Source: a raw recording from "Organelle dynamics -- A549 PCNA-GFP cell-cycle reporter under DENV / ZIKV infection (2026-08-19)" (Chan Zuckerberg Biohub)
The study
Live A549 human lung adenocarcinoma cells (ATCC CCL-185), endogenously tagged with PCNA-GFP and seeded at 70,000 per well, were left uninfected or infected with Dengue or Zika virus at MOI 5, then imaged in 3D on the mantis label-free and light-sheet microscope. The collection has 25 fields per condition.

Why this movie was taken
It is one field of the uninfected control, well B2, for comparison with Dengue (B3) and Zika (B4). Left panel: PCNA fluorescence in white, a reporter of DNA replication foci and S phase. Right panel: label-free phase of the same field, one plane. 67 frames, 30 min apart, from 5 to 38 h after the other wells were infected; 0.227 µm per pixel. No channel marks infection, and virtual-stain channels are not shown. The fluorescence is a projection that may miss part of the cells' depth, reduced in size, with gamma 0.55 and fixed contrast; the brightest parts can saturate. Bleaching, drift and focus are uncorrected. Fields of one well may overlap, so they are not independent replicates. The field was not chosen for what it shows and may be uneventful.

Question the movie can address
How do the PCNA signal and the cells' appearance behave over time without virus?

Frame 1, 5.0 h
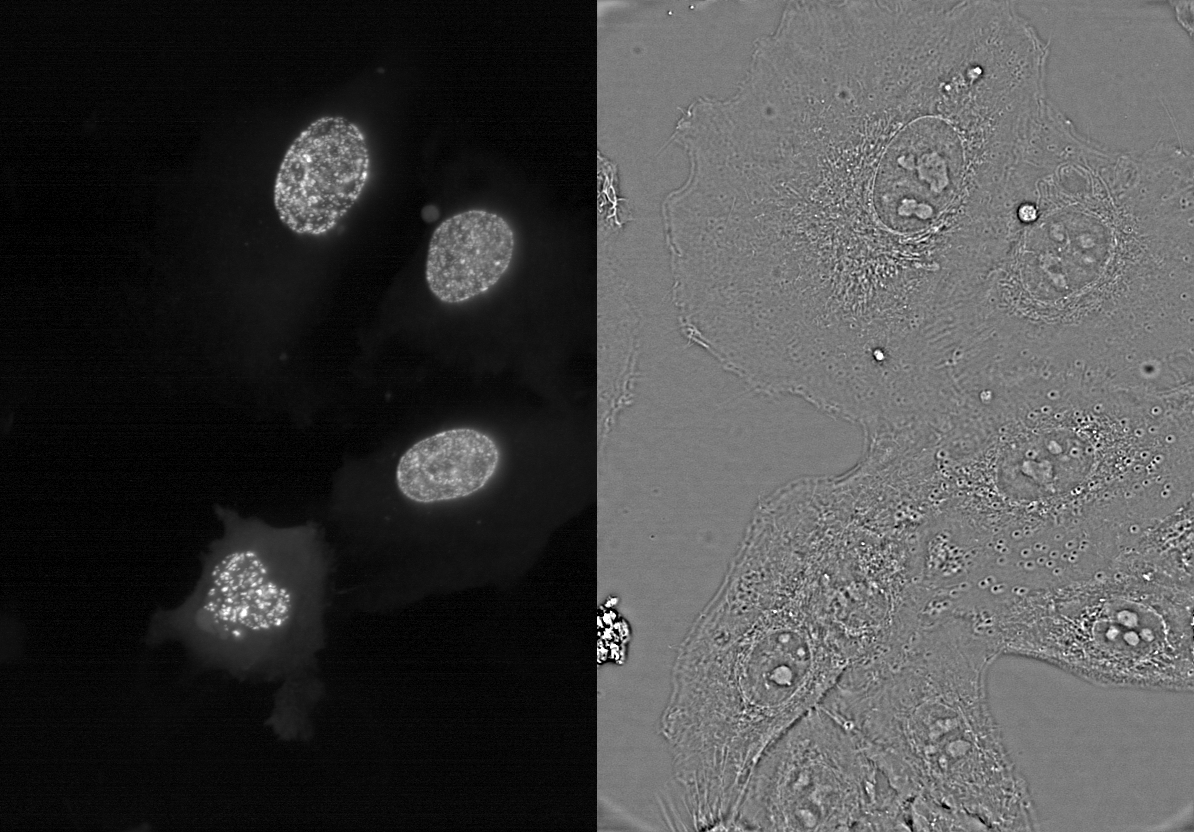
These A549 cells form a spread, partly confluent epithelial-like patch, and their nuclei report the cell cycle through endogenous PCNA-GFP. PCNA is the sliding clamp that holds DNA polymerases on the template. In G1 and G2 it is mostly diffuse in the nucleus; in S phase it gathers at replication sites, typically as many fine foci early, then perinuclear and perinucleolar foci, then fewer, larger ones late. This uninfected field sets the baseline of cycling, division and shape against which Dengue and Zika effects can be judged.

Four nuclei carry clear PCNA signal, and all look punctate, so they are probably replicating. The two middle nuclei have fine, dense foci, one with an outlined rim and internal contours, while the uppermost has brighter, more distinct foci. The lowest has coarse clusters in a lobed nucleus and more cytoplasmic PCNA; late S is possible, but so is a stressed cell, and only its later course will tell. Several other cells have intact nuclei and nucleoli in phase but almost no PCNA signal. They may be untagged, low-expressing or out of cycle, or missed by the projection. Most cells are flat, with thin lamellae, perinuclear granules and, in some, abundant vesicles or droplets.

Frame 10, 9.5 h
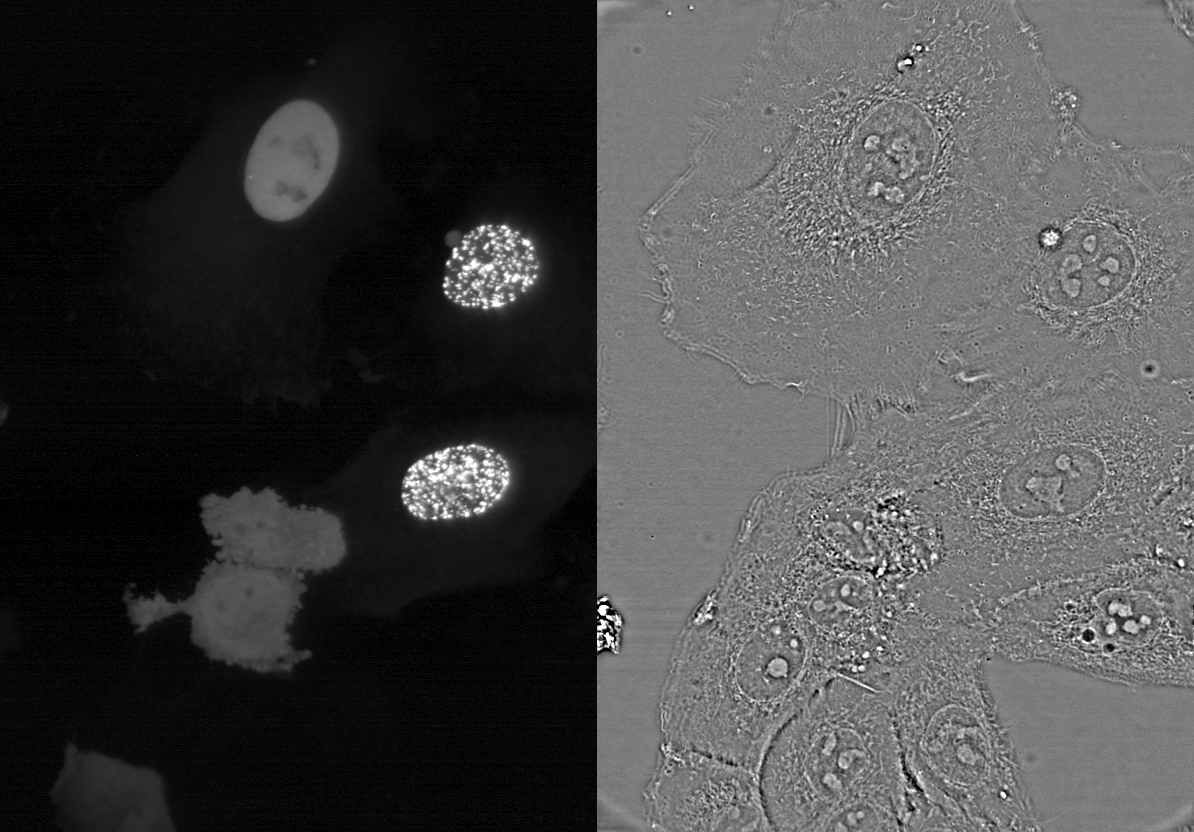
The labelled cells are moving through an ordinary cycle, out of step with one another. The uppermost cell finishes S phase: its foci coarsen by 6.5 h, thin to a few at 7 h, and by 8 h PCNA is diffuse, leaving nucleoli dark. As replication ends, clamps are unloaded from DNA and return to the mobile nuclear pool, so this cell is probably in G2. The two middle nuclei trail it by about 3 h, their fine pattern giving way to bright, discrete foci as replication probably shifts to later-replicating domains.

The lowest cell was in late S rather than stressed. Only a few tiny foci remain at 6 h, and by 7.5 h it is a round mitotic cell filled with PCNA around a darker central bar, probably the metaphase plate, so G2 lasted only about 1.5 h. It is two daughters by 8 h. By 9.5 h they have flattened and rebuilt nuclei with nucleoli, but PCNA remains weak and almost even between nucleus and cytoplasm, as expected when nuclear envelope breakdown mixes the pools and early G1 nuclei re-accumulate little PCNA.

Another labelled cell spreads into the field at the lower edge from 5.5 h. It is blebbing, with PCNA throughout, so it is probably a daughter fresh from mitosis; it is now the lowest labelled cell.

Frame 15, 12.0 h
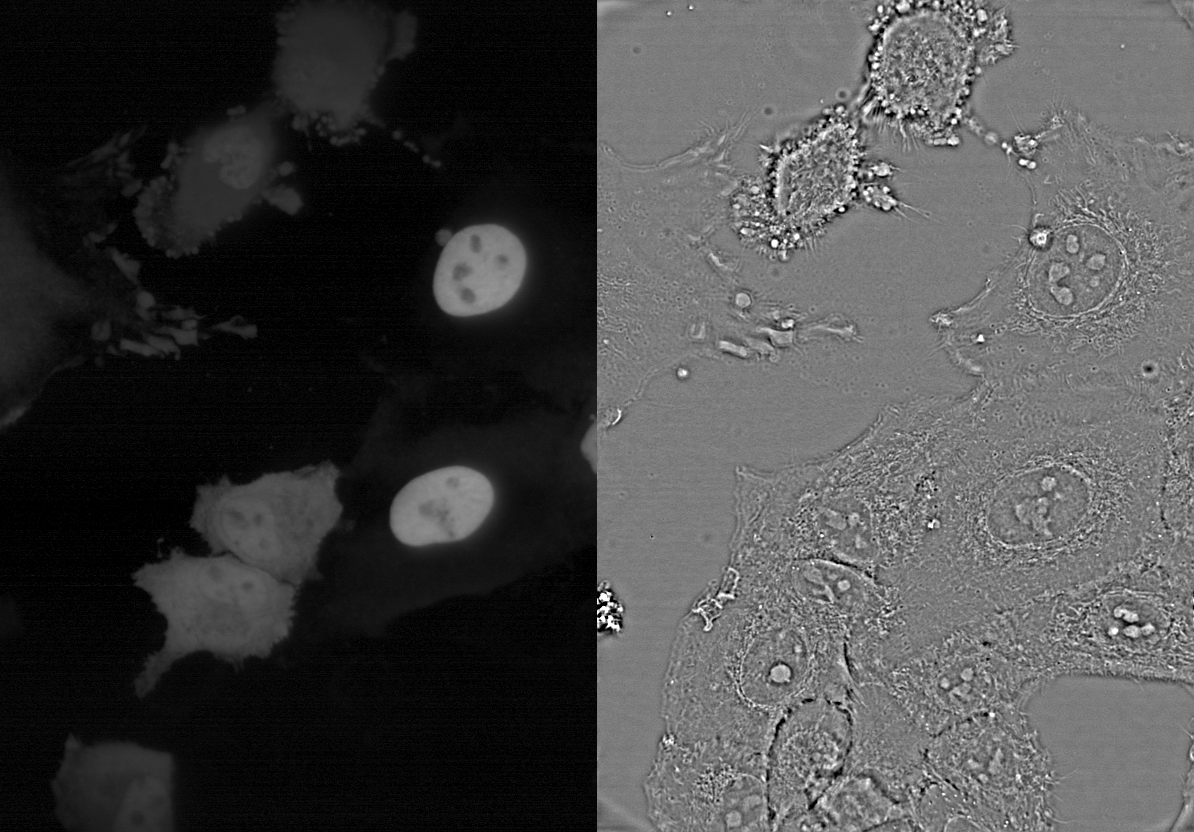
The uppermost cell goes through mitosis, confirming G2 after roughly 3 h of diffuse PCNA. At 11.0 h it has rounded on retraction fibres and PCNA fills the whole cell, so the nuclear envelope has broken down. By 11.5 h it has split into two blebbing daughters, which begin re-spreading; by 12 h PCNA is slightly enriched in one re-forming nucleus.

The two middle nuclei finish S phase almost together. Dense foci persist at 10.0 h, drop to a few by 10.5 h, and are gone by 12 h, leaving bright diffuse PCNA around dark nucleoli. This abrupt end suggests the last replicons complete and clamps unload; both cells are probably in G2. Their synchrony could mean they are sisters.

A cell without visible PCNA also divides at 10.0–10.5 h, and another rounds at 11.5 h, apparently dividing by 12 h. Lack of signal therefore does not mean out of cycle; these cells are more likely untagged or low-expressing. The earlier daughters stay dim and foci-free, consistent with G1.

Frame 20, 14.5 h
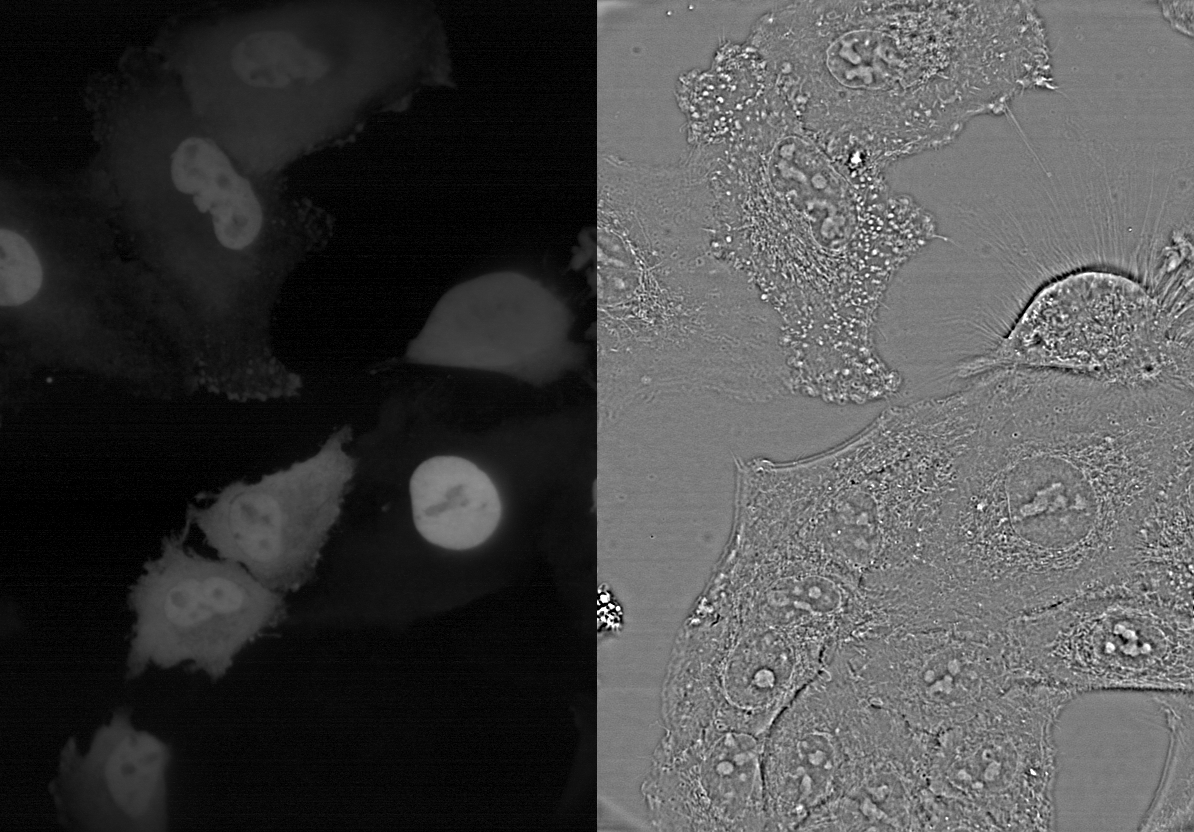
The first of the two middle cells enters mitosis, confirming G2 after roughly 3 h of diffuse PCNA. Its nucleus holds smooth signal and clear nucleoli until 13.5 h. At 14.0 h the envelope is indented and the nucleoli are losing definition, probably late prophase. By 14.5 h the cell has rounded on retraction fibres and PCNA fills it, so the envelope has broken down. Its neighbour still keeps PCNA in an intact nucleus, which has become rounder, so the pair is only loosely synchronous.

The uppermost cell's daughters flatten by 13 h, joined until about 14 h by a short bridge, probably the midbody. Both rebuild lobed nuclei and re-import PCNA, one more strongly than the other. The older daughters, over 6 h from division, still keep much PCNA in the cytoplasm despite slight nuclear enrichment. Slow nuclear recovery is therefore not general to early G1 here, although the older pair's compact, thicker cytoplasm may exaggerate the contrast. None of the four has foci, so none visibly replicates yet.

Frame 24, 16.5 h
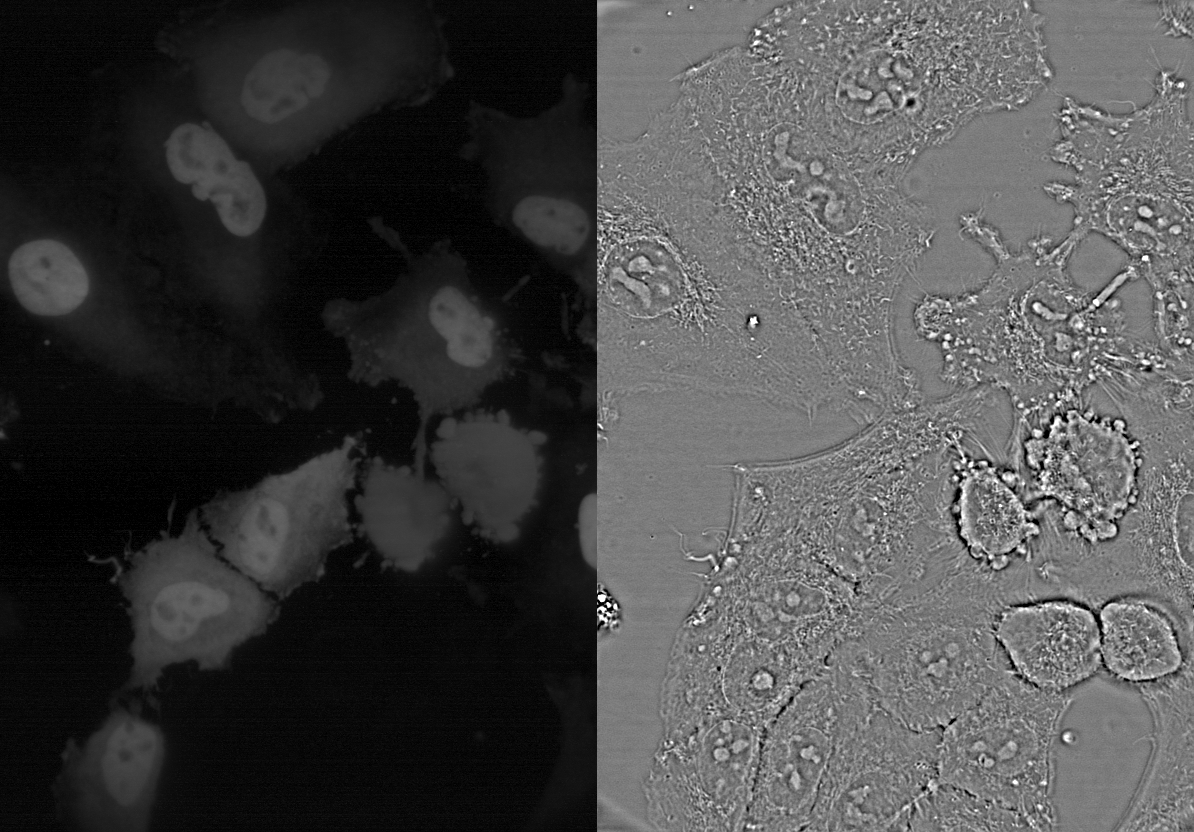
The second middle cell completes mitosis, trailing its neighbour by about 1.5 h after roughly 4 h of diffuse PCNA. At 15.5 h its nucleoli lose definition and the nuclear signal turns mottled, as expected when chromatin condenses in prophase. By 16.0 h the cell is round and PCNA fills it at much lower intensity, since envelope breakdown dilutes the nuclear pool into the whole cell. A faint darker central bar is probably the metaphase plate, which excludes PCNA. By 16.5 h it has become two blebbing daughters. A cell without visible PCNA keeps similar time, rounding with an apparent plate at 16.0 h and cleaving by 16.5 h.

The first middle cell's daughters show nuclear PCNA enrichment by 15.5 h, within about an hour of their mother's mitosis, then flatten while a bridge, probably the midbody, still links them. Such rapid re-import makes the oldest pair, still rich in cytoplasmic PCNA after 8 h, look increasingly atypical. No daughter shows replication foci yet.

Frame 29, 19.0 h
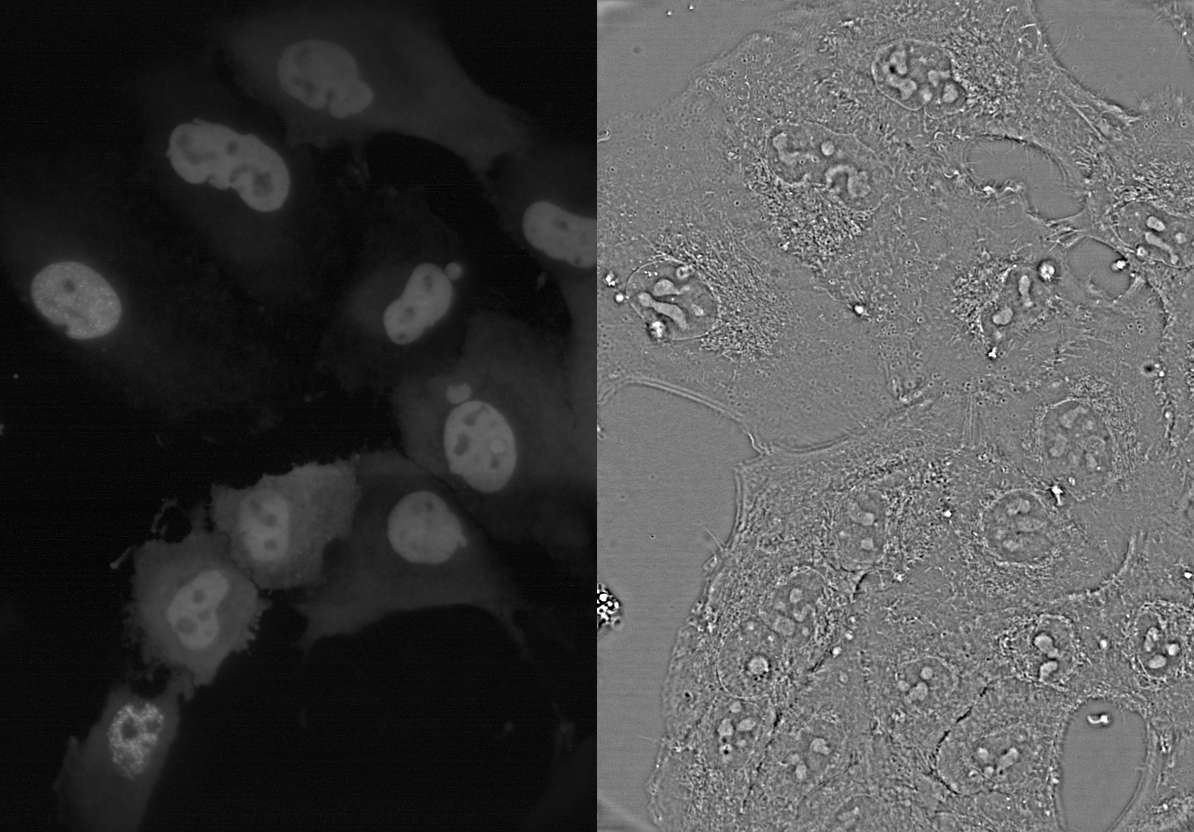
Two nuclei appear to start DNA replication. In the lowest labelled cell, diffuse PCNA gathers into bright, coarse clusters between 17.5 and 18.0 h, and these persist around dark nucleoli to 19.0 h. Clamp loading at newly fired origins is the likeliest cause, about 12.5 h after this cell appeared as a probable new daughter. Early S is usually described as small scattered foci (PMC3447815), but in another uninfected field of this well nuclei pass from faint specks to similar clusters within about an hour, so 30 min sampling could miss the finest stage. The nucleus nearest the open left edge turns finely granular by 19.0 h, a more typical early-S pattern if it lasts.

The second middle cell's daughters flatten and enrich PCNA in round nuclei by 17.0 h, then the nuclei enlarge and nucleoli sharpen, as import and decondensation proceed. One keeps a small PCNA-positive body beside its nucleus, probably a micronucleus from a mis-segregated chromosome. A similar body beside a daughter of the first cell matches a refractile sphere. Its mother carried the same kind of sphere, also PCNA-positive, until 14.0 h, so an inherited vesicle is likelier than a micronucleus or midbody remnant. The unlabelled pair also re-spreads. The oldest pair still retains cytoplasmic PCNA.

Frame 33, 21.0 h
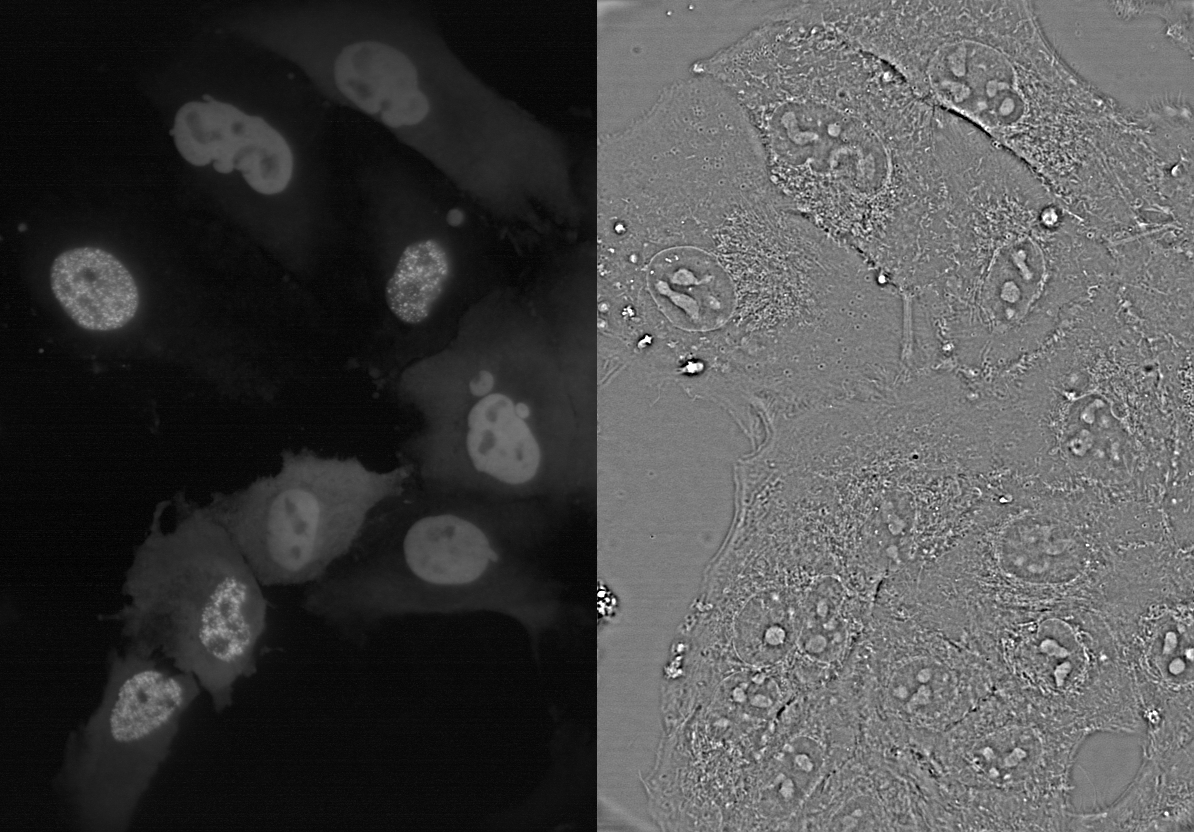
Two more G1 cells begin replicating, so four labelled nuclei now carry foci. In the lower cell of the oldest pair, PCNA jumps from diffuse to coarse clusters around the nucleoli by 20.0 h, about 12 h after division, while its sister stays diffuse. The replicating cell has also cleared much of its cytoplasmic PCNA, which falls from about half the nuclear level at 18.5 h to about a third at 20.5 h; its sister's remains at roughly three quarters. PCNA is therefore still accumulating in these nuclei late in G1, at different rates in two sisters. A daughter of the first middle cell turns punctate at 21.0 h, after only about 6 h, so G1 length varies widely here without virus.

The lowest labelled cell's clusters become smaller, more numerous and more widespread as its nucleus enlarges, which favours S phase over damage. The left-edge nucleus keeps its fine foci and is probably in early S.

In the daughter with the suspected micronucleus, a second PCNA-positive body that overlapped the nucleus emerges at its edge, probably another micronucleus or a bleb. By contrast, the body beside the newly replicating daughter stays smooth and moves with the refractile sphere, as a vesicle would. Spreading cells also close gaps in the upper sheet.

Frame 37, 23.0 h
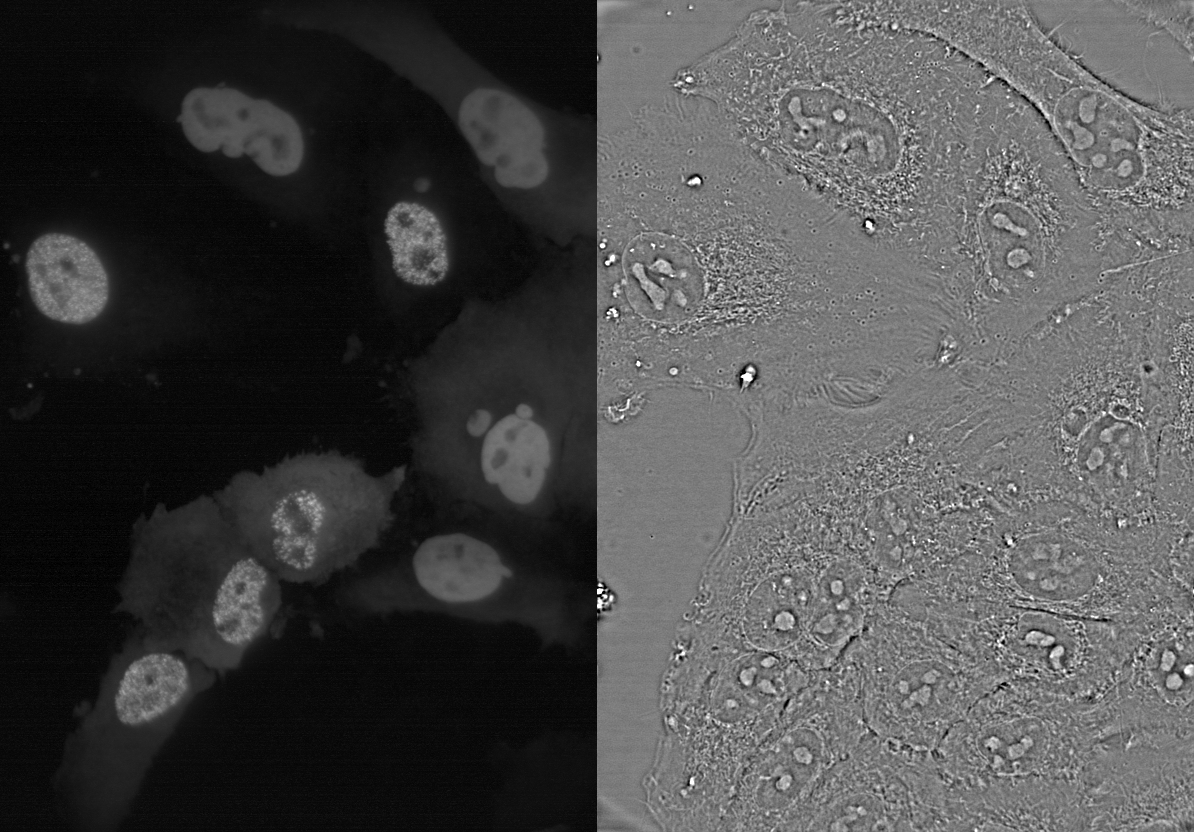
The sister in the oldest pair now enters S phase, so both cells that kept cytoplasmic PCNA have started replicating, about 2.5 h apart. Its nucleus is diffuse at 22.0 h and carries bright, coarse clusters around the nucleoli by 22.5 h, roughly 14.5 h after division. Such an abrupt onset fits rapid clamp loading at many origins. It replicates with about half the nuclear level of PCNA still in its cytoplasm, against about a fifth in its sister, so complete import is not needed to start S.

The replicating daughter of the first middle cell shows the likely next step: its foci become denser and fill an enlarging nucleus, probably as more domains fire. The left-edge nucleus keeps its fine pattern, but with less contrast than at 21 h.

The two upper nuclei remain diffuse, 11.5 h after division, and one cell glides along and away from its sister. Round, outlined bodies beside the micronucleated daughter's nucleus match both PCNA-positive bodies, strengthening the micronucleus reading. Spreading neighbours close the lower gap, and no new labelled cell divides.

